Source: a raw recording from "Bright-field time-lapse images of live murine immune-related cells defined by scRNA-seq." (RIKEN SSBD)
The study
The depositors filmed single live mouse cells in bright field, then isolated each with an automated cell picker and profiled it by single-cell RNA sequencing, which gave its type. One set covers three cell lines (T cell, leukemia, hematopoietic progenitor); another covers primary blood CD4+ T, CD8+ T and B cells.

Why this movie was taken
It is one of many recordings in a collection pairing the appearance of live cells with a sequencing-based identity; it was not chosen for any event. It shows one cell assigned to the T cell line, apparently imaged in a mixture of the three lines (inferred from the file name). Greyscale transmitted light, one focal plane, Nikon Ti2-E, 20x objective; brightness is optical contrast and depends on focus, with no reporter. 30 frames, 1 min apart, 0 to 29 min. Field 32 x 32 µm, enlarged 4x (0.08 µm per pixel as shown; original 0.32 µm), with fixed contrast and no frames dropped or averaged. The crop appears re-centred on the cell each frame (inferred), so travel across the dish cannot be read. No treatment or control is recorded; medium, temperature and substrate are unknown.

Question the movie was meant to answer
What do the outline, size and internal texture of a single cell of this type look like in bright field, and do they change over 29 min?

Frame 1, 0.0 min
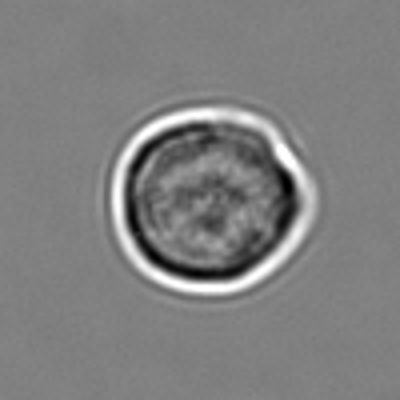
This is a single mouse T-lineage cell from a cultured line, filmed live before sequencing gave it its identity. A lymphoid cell like this typically has a large nucleus within a thin rim of cytoplasm holding mitochondria, ribosomes and small vesicles. Beneath its plasma membrane lies an actomyosin cortex whose tension pulls an unattached cell toward a sphere, and local actin growth or a weakened cortex lets the membrane push outward. The recording asks whether this body plan, visible only as refractive contrast, holds steady or remodels over half an hour without any recorded stimulus.

The cell now looks intact and mostly rounded, with a smooth, continuous, strongly refracting edge. It is roughly 14 µm across, well above the 6 to 8 µm usual for resting mouse T cells and in keeping with a growing, cycling line. Its symmetry is broken on one side, where the surface dips inward beside a blunt, broad bulge. That is probably a local cortical deformation, either a short actin-driven protrusion or a shallow bleb; one frame cannot separate these, or show whether it is growing or retracting. The interior is mottled with darker central patches, possibly chromatin or nucleoli with overlying organelles, but no nuclear boundary can be assigned confidently. I see no condensed chromosomes, cleavage furrow or fragmentation that would suggest division or death.

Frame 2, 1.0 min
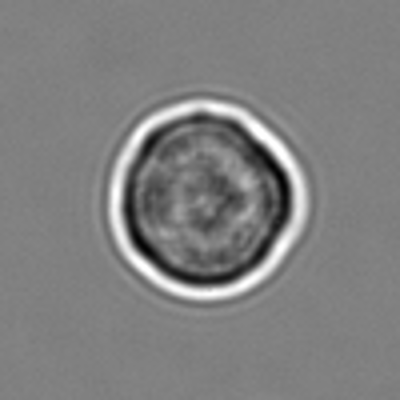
The cell is relaxing its lopsided side back toward a sphere while its surface stays mobile elsewhere. Within one minute the indentation has almost flattened out and the blunt bulge beside it has become a broad, low shoulder. The cell is now nearly as wide in one direction as the other, with little change in overall size, so it has probably redistributed its contents rather than swollen or shrunk.

A minute is long enough for cortical actin, which in other cells turns over in tens of seconds, to reassemble under the membrane and for myosin to pull a bulge in. This fits a retracting bleb or a short-lived protrusion equally well. The new slight corners and flatter stretches around the outline suggest that cortical tension is still uneven.

The dark central patches have also rearranged, perhaps as organelles or the nucleus shifted. A loosely attached cell rolling, or a small focus change, could produce part of both changes.

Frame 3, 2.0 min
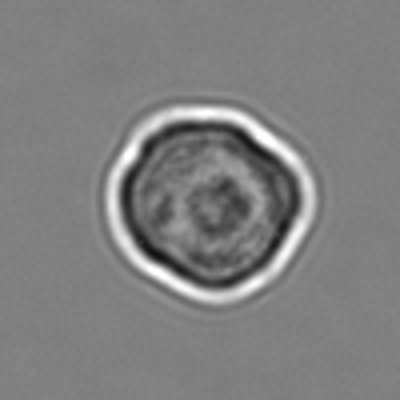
The cell has not settled into a sphere: its cortex is now deforming at several places at once. Shallow dips separate broad, blunt lobes around the outline, and the shoulder has pushed out again, making the cell about 1 µm wider along that axis with little change across it. The rounding I described at 1 min was therefore a passing shape, not steady relaxation.

Alternating dips and lobes probably reflect uneven cortical tension, with myosin drawing some patches inward while cytoplasm pushes out where the cortex is softer or actin is growing. The lobes are wide and low, unlike the small hemispherical blebs typical of dying cells, and the edge stays continuous.

Within the enlarged shoulder, a dark arc now lies inside a paler crescent. This could be organelle-poor cytoplasm entering the lobe, or just an edge fringe. The dark central material looks more compact, a cluster about 5 µm across, but rotation or refocusing could explain that, and I cannot call it the nucleus.

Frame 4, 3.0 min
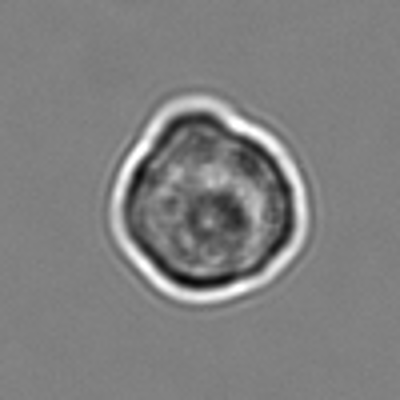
The cell has pushed part of its surface out into a blunt lobe, about 6 µm wide at its base and flanked by shallow dips, while the shoulder that enlarged at 2 min has been partly drawn in. The lobe may not be wholly new. Outline and interior both fit a turn of the cell by roughly 20° during this minute, which would bring a low lobe already present at 2 min close to this place. It now stands out mainly because its tip advanced by about half a micron and its flanks sank inward. The cell lost about 0.8 µm along the old axis and gained as much along the new one, so it has probably displaced cytoplasm between regions, with little net volume change.

Rolling in the image plane cannot have carried the shoulder into the lobe, because the turn runs the other way. The dark central cluster persists with its pale centre, which suggests a real internal structure, though tilting remains possible and its identity is unknown.

Cortical contraction beside the lobe could be squeezing cytoplasm through a weaker patch, or local actin assembly could be driving it. The lobe contains grey, textured material rather than looking clear, but that does not distinguish a bleb from an actin-filled protrusion.

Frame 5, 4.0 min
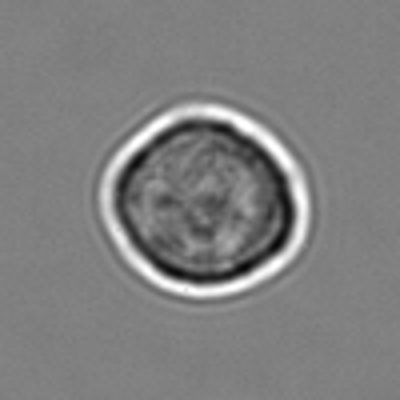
The cell has withdrawn the lobe it pushed out a minute ago and moved back toward a rounder shape, probably because its cortex regained tension there. The dips flanking the lobe have mostly smoothed out, leaving a slight notch on one side. The cell is about 1 µm shorter along the lobe's axis and about 1 µm wider across it, so cytoplasm squeezed out of the lobe has probably gone into the flanks, with no clear change in volume.

The lobe was distinct in only one frame, so it lasted less than about two minutes as a prominent bulge. In other cells, blebs often retract within a minute or two as actin and myosin reassemble beneath the membrane, which fits, but brief actin-driven protrusions can be equally short.

The dark central cluster has faded into smaller, weaker patches. Organelles may have dispersed, but a vertical shift or tilt of the cell could do the same, so my 3 min argument from its persistence is weaker.

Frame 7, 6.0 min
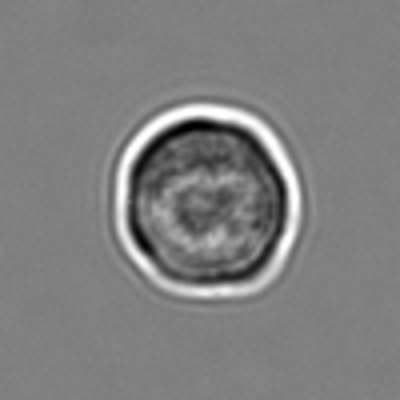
The cell has drawn itself into a slightly smaller, rounder profile, again by a detour. It first flattened, with a shallow dip on one flank and a blunt lobe pushed out at one end. Within the next minute it pulled that end in by about 1 µm and bulged out beside it. Its longest diameter fell from about 14.7 to 13.9 µm while its shortest stayed near 12.8 µm, and the long axis swung by about 40°, so the rounding at 4 min was another pause in continuing deformation.

The projected area is down by only about 5%. Cortical contraction has probably made the cell a little taller, which needs no loss of volume, although a focus shift could produce so small a change. Flat facets and soft corners remain, so cortical tension is probably still uneven.

The dark central material is distinct again, now about 5 µm across within a paler ring. Its return makes lasting organelle dispersal at 4 min less likely than tilt or vertical movement, though its identity remains unknown.

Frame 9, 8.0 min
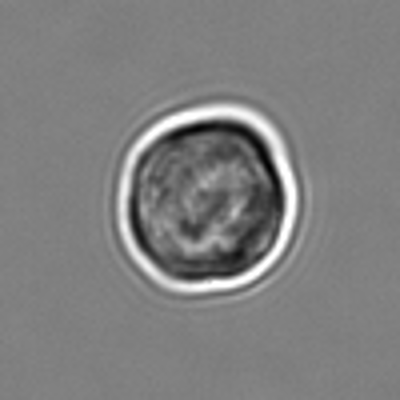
The cell contracts further, to its most compact profile so far, while its cortex keeps shifting where it pulls. It briefly rounded out at 7 min, smoothing several of the facets at one end, then by 8 min it had flattened along one shoulder and formed shallow dips on a flank and at the opposite end, with a blunt corner between the flattened shoulder and the flank. Both diameters fell by about half a micron in that last minute, and the projected area is about 10% below its value at 4 min. The cell has probably drawn in and grown taller, though focus could contribute. The dips are shallow, and no large lobe like that at 3 min formed, so local differences in actomyosin tension are probably enough to explain them.

Inside, the dark central cluster has lost its pale ring and become an oblique band beside a pale streak. A darker zone between the streak and the cell edge is present at 7 min and stronger at 8 min. Organelles may be gathering on that side as the cytoplasm is pushed about, perhaps around a turning nucleus, but tilt of the whole cell could also produce this pattern.

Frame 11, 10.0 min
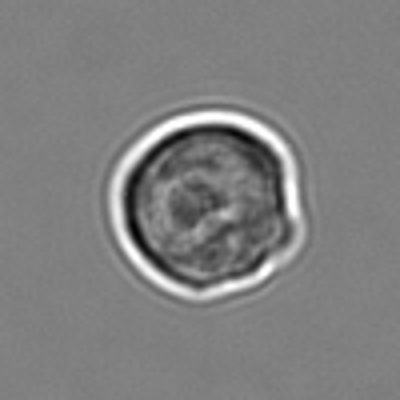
The cell is pushing out a small, well-defined protrusion, its most local deformation so far. At 9 min most of the outline had rounded up except for a blunt corner with an unusually thin, faint edge. By 10 min that corner had become a bulge about 4 µm wide and 1.5 µm high, notched at both sides, while the stretch beside it flattened and ended in an angular corner.

A thin line continues the cell-body contour across the bulge's base. This favours a bleb, in which membrane separates from the cortex and cytoplasm pushes it outward, and the faint rim would suit thin or organelle-poor contents. A small actin-rich ruffle tilted out of focus remains possible. A single bulge on an otherwise intact cell does not indicate death.

Inside, the dark zone near the edge has dispersed, so lasting organelle gathering there looks unlikely. The pale oblique streak persists through all three frames beside a re-compacted dark cluster, suggesting real internal structure of unknown identity.

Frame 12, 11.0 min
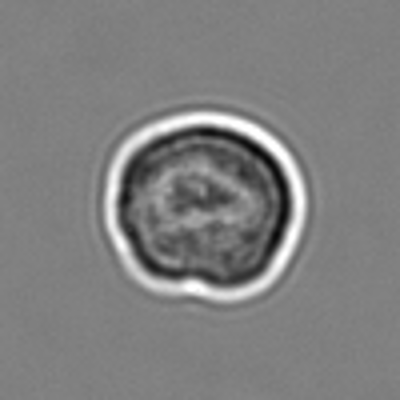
The cell has turned by about 30° in the plane of view, and within the same minute it has largely absorbed its small bulge. The pale streak swings from oblique to nearly level with the dark cluster still beside it, and the outline matches the earlier one best when turned by a similar amount. The whole cell therefore probably swivelled, as a loosely attached cell can, rather than its contents moving alone.

Allowing for that turn, the bulge's site is now a rounded shoulder whose rim is nearly as strong as its neighbours', and the former angular corner has been carried along and blunted. In other cells a bleb stops growing after 10 to 30 s and is pulled back over the next 1 to 2 min as a new cortex forms and contracts (PMC4632591). This speed fits, but a brief ruffle could vanish as quickly.

Between shoulder and corner, in a stretch already flattened at 10 min, the cell now has a sharp dip about half a micron deep, probably from local cortical contraction. It is single and shallow, so I do not read it as a cleavage furrow. The projected area has risen by about 5%, so the cell is relaxing from its compact state, with no sign of breakdown.

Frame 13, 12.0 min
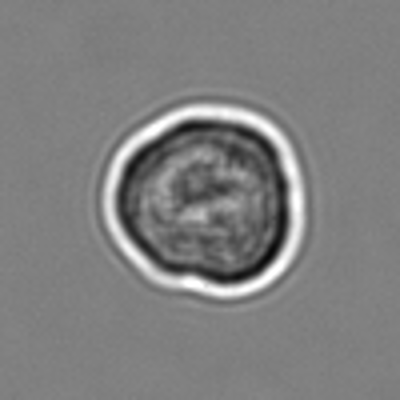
The cell is easing its sharp dip while its cortex draws in elsewhere. The dip stays at the same place on the outline but becomes shallower, as though the local contraction is relaxing or cytoplasm is refilling behind it. It has not deepened and has no partner directly opposite, which makes a cleavage furrow still less likely. Meanwhile, one upper flank has flattened into a shallow hollow, a slight dent has formed on the far side, and the surface between them bulges as a broad shoulder. Both diameters are nearly unchanged, so this is probably redistribution of contents under uneven actomyosin tension rather than swelling.

Inside, the pale streak is brighter at one end and tilted again, with the dark cluster still beside it. Because the streak tilts while the dip stays put, simple in-plane rolling, which I allowed at 11 min, explains this interval poorly. The contents may be shifting within the cell, although a small tilt or focus change could alter the texture similarly.

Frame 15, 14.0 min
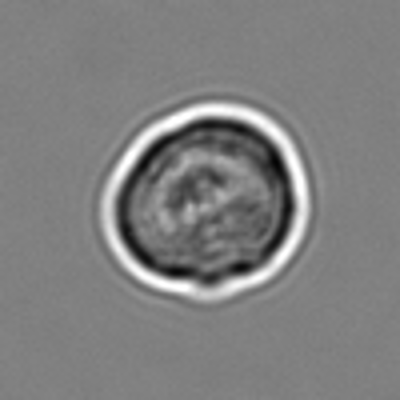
The cell has pushed out a second small bulge and is already drawing it in. The bulge rose within a minute, right beside the lingering dip, and was about 3 to 4 µm wide at 13 min. By 14 min it had shrunk to a nub roughly 2 µm across, mainly because its far side closed in toward the dip. Its rim is fainter, and at 13 min the dark band lining the cell edge was interrupted there, which favours a bleb: the cortex tore or detached, cytoplasm pushed through, and actomyosin is probably rebuilding from the margin. A small ruffle remains possible.

Both flanks at the opposite end also flattened at 13 min, leaving a blunt crown. One has since rounded out, and the cell is about half a micron broader, so contraction probably drove the bulge and then relaxed.

The dark cluster keeps its oblique orientation while the pale streak breaks into spots, so wholesale rolling is unlikely, though tilt is not excluded.

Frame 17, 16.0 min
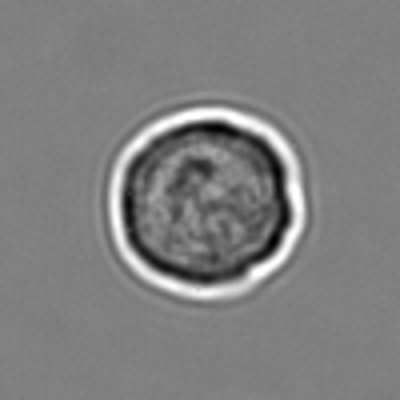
The cell has absorbed the nub and tightened into a smaller, rounder profile, while its cortex gives way at a new place. By 15 min the nub had merged into a broad, blunt end. A dip persisted on one side of it, and the flank opposite that dip drew in, leaving an angular outline. By 16 min that flank had mostly rounded out. The cell has lost nearly 1 µm in width and about half that in height, so contraction has probably made it taller, although a focus shift could contribute.

The dip has sharpened into a small step beside a low stretch of faint rim, as though the old bulge site is still weakly supported. About a quarter of the outline or less away, a shallow bulge roughly 3 µm wide has appeared between two notches. Raised cortical tension may be pressing cytoplasm against softer patches, but its normal-looking rim makes a bleb less certain than before.

The dark cluster keeps its off-centre place as a hooked band, arguing against wholesale rolling, while finer texture elsewhere has rearranged.

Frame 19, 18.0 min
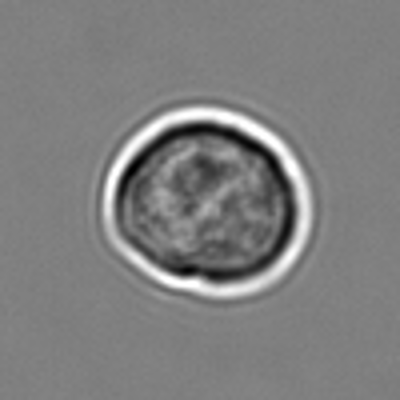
The cell has given up its compact shape and is widening at both ends. By 17 min the shallow bulge, its notches and the nearby step had smoothed into an even curve, so that patch of cortex has probably regained support. A blunt corner meanwhile formed across the cell, beside a flattening flank. By 18 min it had become a broad lobe with a thin edge, and a new small step marked the far end of the flattened flank. The opposite side moved out about as far, by roughly half a micron since 16 min, but kept a normal edge, so the weak-edged site is new while the widening itself is two-sided. The cell is about 1 µm wider with its height nearly unchanged and its area up by about 4%, so the tightening at 16 min was temporary. The cell has probably flattened a little, though a focus change could add to the apparent spread.

The dark cluster keeps its off-centre place, so rolling explains the change poorly. Beside it the pale oblique streak is continuous again, which suggests that its breakup at 14 min was a passing tilt or focus effect; a nuclear fold is one possibility.

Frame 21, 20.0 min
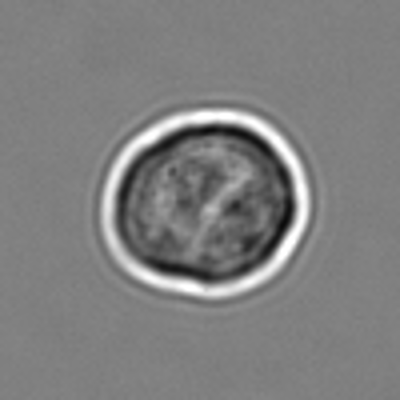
The cell keeps its size while its long axis swings by about 40° within a minute. At 19 min it had straight sides meeting at blunt corners, one of them beside the former step. By 20 min the end farthest from the thin-edged lobe had drawn in by up to 0.7 µm and the shoulder diagonally across had flattened by about 0.5 µm, while the flank between them pushed out by about as much. A shallow hollow remains by the corner next to the former step. The interior turned by only about 10°, so most of the swing is probably reshaping, with cortical contraction along one diagonal displacing cytoplasm into the other. The former thin-edged lobe has regained some of its edge band, perhaps as actomyosin resupports it.

The pale streak has grown from about 5 to 8 µm, gaining a bent extension toward the hollow, while the dark cluster has weakened into scattered patches on both sides. A deepening nuclear fold could do this, but so could a crease in the cell surface, since the streak points toward the hollow, or a tilt bringing more of an existing structure into focus. Without visible chromosomes or paired furrows, I do not read it as division.

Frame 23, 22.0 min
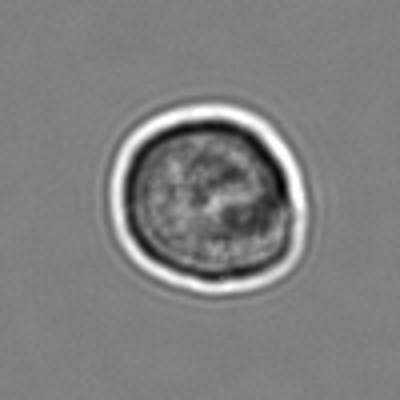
The cell has opened a weak patch of cortex at the hollow seen at 20 min and, within a minute, shifted its protrusive site along the neighbouring flank. At 21 min a faint-rimmed bulge about 3 µm wide stood beside a sharp step, on the same flank as the bulge at 13 min. The projected area was then about 6% smaller than a minute earlier, and about half of that had returned by 22 min, so a brief contraction may have raised the pressure that pushed cytoplasm through the weak patch. Blebs in Dictyostelium also favour inward-curved regions, where membrane tension helps detach the membrane (PMC5532237). By 22 min that site had nearly smoothed out, while a broader, thin-edged lobe with pale, granular contents occupied the adjacent flank, bounded by a break in the dark edge band. This could be one bleb resealing behind and detaching ahead, as in the "circus" blebs of other cells, or two separate protrusions.

The pale streak has shortened to about 4 to 5 µm and turned nearly level, opposite to the lobe's shift, so in-plane rolling alone cannot explain both. Its lengthening at 20 min was therefore temporary, which weakens the deepening-fold reading. Dark material has gathered between it and the lobe, perhaps displaced organelles, though tilt remains possible.

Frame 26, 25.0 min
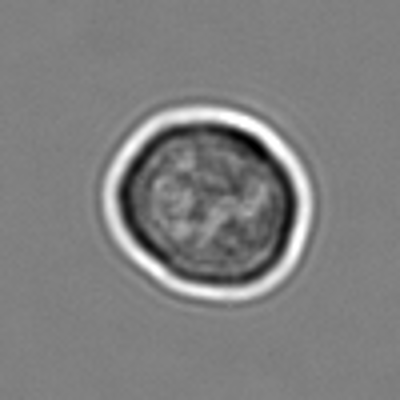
The cell has resupported the lobe's thin edge and kept its size, while contraction moves to other flanks. By 23 min the break in the dark edge band had closed and the lobe had become a blunt corner, beneath a new hollow in the neighbouring flank. At 24 min that hollow persisted, a second flank almost opposite it had flattened, and the end between them pushed out, with a brief faint patch in its edge band. By 25 min the first hollow had nearly filled, while the second flank stayed flat. Outline and interior turned together by roughly 15° one way and then back by 24 min, so the cell probably rocks slightly on a loose hold. Its projected area is up by only about 3% and its longest diameter is unchanged, so there is little real spreading.

The faint patch could mark weak cortex moving on around the cell, but the closed edge at 23 min, and the rocking, which accounts for part of the lobe's shift, make my circus-bleb suggestion no stronger.

Inside, the dark material near the lobe faded within a minute, so stable organelle gathering is unlikely. The pale streak now forms two oblique segments, perhaps through reshaping of a nuclear or surface fold, or tilt.

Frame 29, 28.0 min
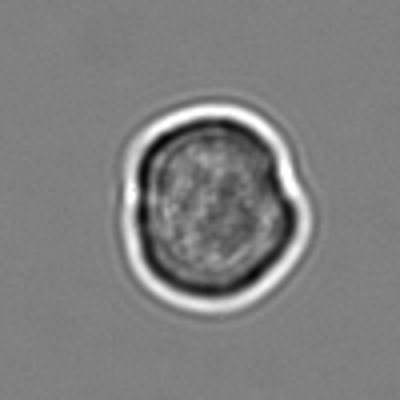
The cell has swung its long axis by about 90° since 25 min, half of it in the last minute, while keeping nearly the same proportions. At 26 min it became faceted, with its largest outline so far, and at 27 min dips cut into one lower flank and the base beside a blunt corner. By 28 min those had smoothed, and a dip about 0.4 µm deep sat above a bulging shoulder, with a smaller notch on the far flank. Across the former long direction the cell is nearly 2 µm narrower than at 26 min and along the other about 1.5 µm longer, yet its own longest and shortest diameters stay near 14.5 to 15 and 13 µm. Contraction probably pushed cytoplasm into a new axis; the grainy interior does not turn with the outline in the last minute, so in-plane rolling explains this poorly, though tilt could contribute.

These dips are roughly opposite, so my earlier argument from unpaired dips no longer applies. A cleavage furrow remains unlikely, because the dips are unequal and shallow, with no separating chromosomes visible.

The pale streak vanished by 26 min and has not returned. The interior lost contrast at that moment and is now finely granular around a diffuse dark patch. That weakens a lasting nuclear fold; refocusing or tilt fits best, with a transient crease possible.

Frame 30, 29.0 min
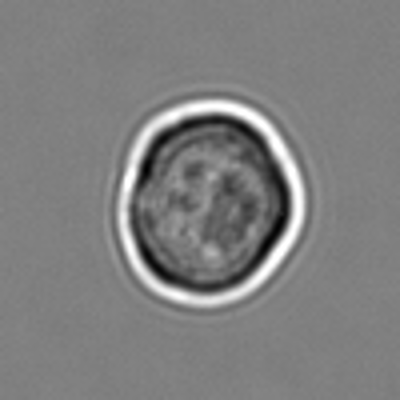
The cell has released the paired dips within a minute, which makes a cleavage furrow less likely still, since an established furrow normally keeps tightening. The larger dip has moved out by roughly 0.7 µm, probably as relaxing cortex let cytoplasm refill it. The small notch opposite has disappeared differently: its floor barely moved, while the flank above it flattened inward by about half a micron and the flank below filled slightly. Length and width are nearly unchanged. The dark edge band is now weak at the former notch, as at earlier sites read as possible blebs, though no clear bulge stands there and tilt could also thin it.

Inside, several distinct dark spots about 1 to 1.5 µm across have replaced the fine granularity, beside the persisting dark patch. They could be nucleoli, chromatin clumps or organelles, and focus may have revealed them.

Over 29 min, this cell stayed intact and near its starting size while its outline remodelled minute by minute. That fits a living, contractile cortex, without showing directed polarity, division or death.

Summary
This T-lineage cell holds its shape through an actomyosin cortex that presses on the cytoplasm: where the cortex contracts the surface dips, and where it weakens or actin grows the surface bulges. Here those sites kept changing without a recorded stimulus. A broad lobe stood out at 3 min and was withdrawn by 4 min. Small, faint-rimmed bulges formed at 10, 13 and 21 min and were absorbed within one to three minutes, behaviour that fits blebs being resupported by new cortex, though brief ruffles remain possible. The cell tightened until 8 min, when its outline was about 10% smaller than at 4 min, and again more weakly at 16 and 21 min, recovering each time, probably by becoming taller and then flatter. Its long axis swung repeatedly, most clearly at 6, 20 and 28 min, with little net elongation. The whole cell probably also swivelled by about 30° between 10 and 11 min and rocked slightly at other times, so not every shape change is cortical. A pale internal streak came and went. The cell stayed intact, with no visible division, death or lasting polarity.

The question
The movie answers this partly. Outline is answered clearly: the cell is rounded but irregular, and it remodels from minute to minute, as the one-sided bulge at 0 min, facets at 4 min, dip at 12 min and oval at 29 min show. Size is answered fairly well: the cell stays between about 12.5 and 15 µm across, with an area that varies reversibly by less than a tenth either side of its mean, but one focal plane cannot give volume. Texture is answered weakly: mottling, a pale streak (clear at 20 min) and dark spots (29 min) change, but tilt and focus may contribute, and no structure can be identified. One cell cannot establish what is typical of its type, although other recordings of the same line also show rounded cells with shallow, shifting lobes.

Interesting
1. The cell's protrusions are short-lived, with faint rims at 10, 13 and 21 min. These three all rose on the same side of the cell, and the 13 and 21 min bulges at nearly the same place, beside a dip or hollow. This could be blebbing from a tense cortex with a softer region; Dictyostelium blebs also favour inward-curved regions (PMC5532237). I am confident of the turnover, moderately of blebs, and less of a lasting weak site. Film F-actin and membrane markers every few seconds, with and without a myosin inhibitor: membrane should leave the cortex before actin returns.

2. A pale streak lengthened to about 8 µm at 20 min, split by 25 min and was gone by 26 min, just as the interior lost contrast. It could be a nuclear fold or a surface crease; its disappearance favours refocusing, tilt or a transient crease. Confidence is low. Three-dimensional imaging with DNA and membrane dyes would separate these.

3. The cell's long axis swung by about 90° between 25 and 28 min, half of it in the last minute, without the interior turning with it in that minute. Coordinated cortical contraction is one explanation, tilting another; confidence is moderate that in-plane rolling is not enough. Surface-bound beads and a nuclear label would reveal rotation, and z-stacks would show whether volume is conserved.

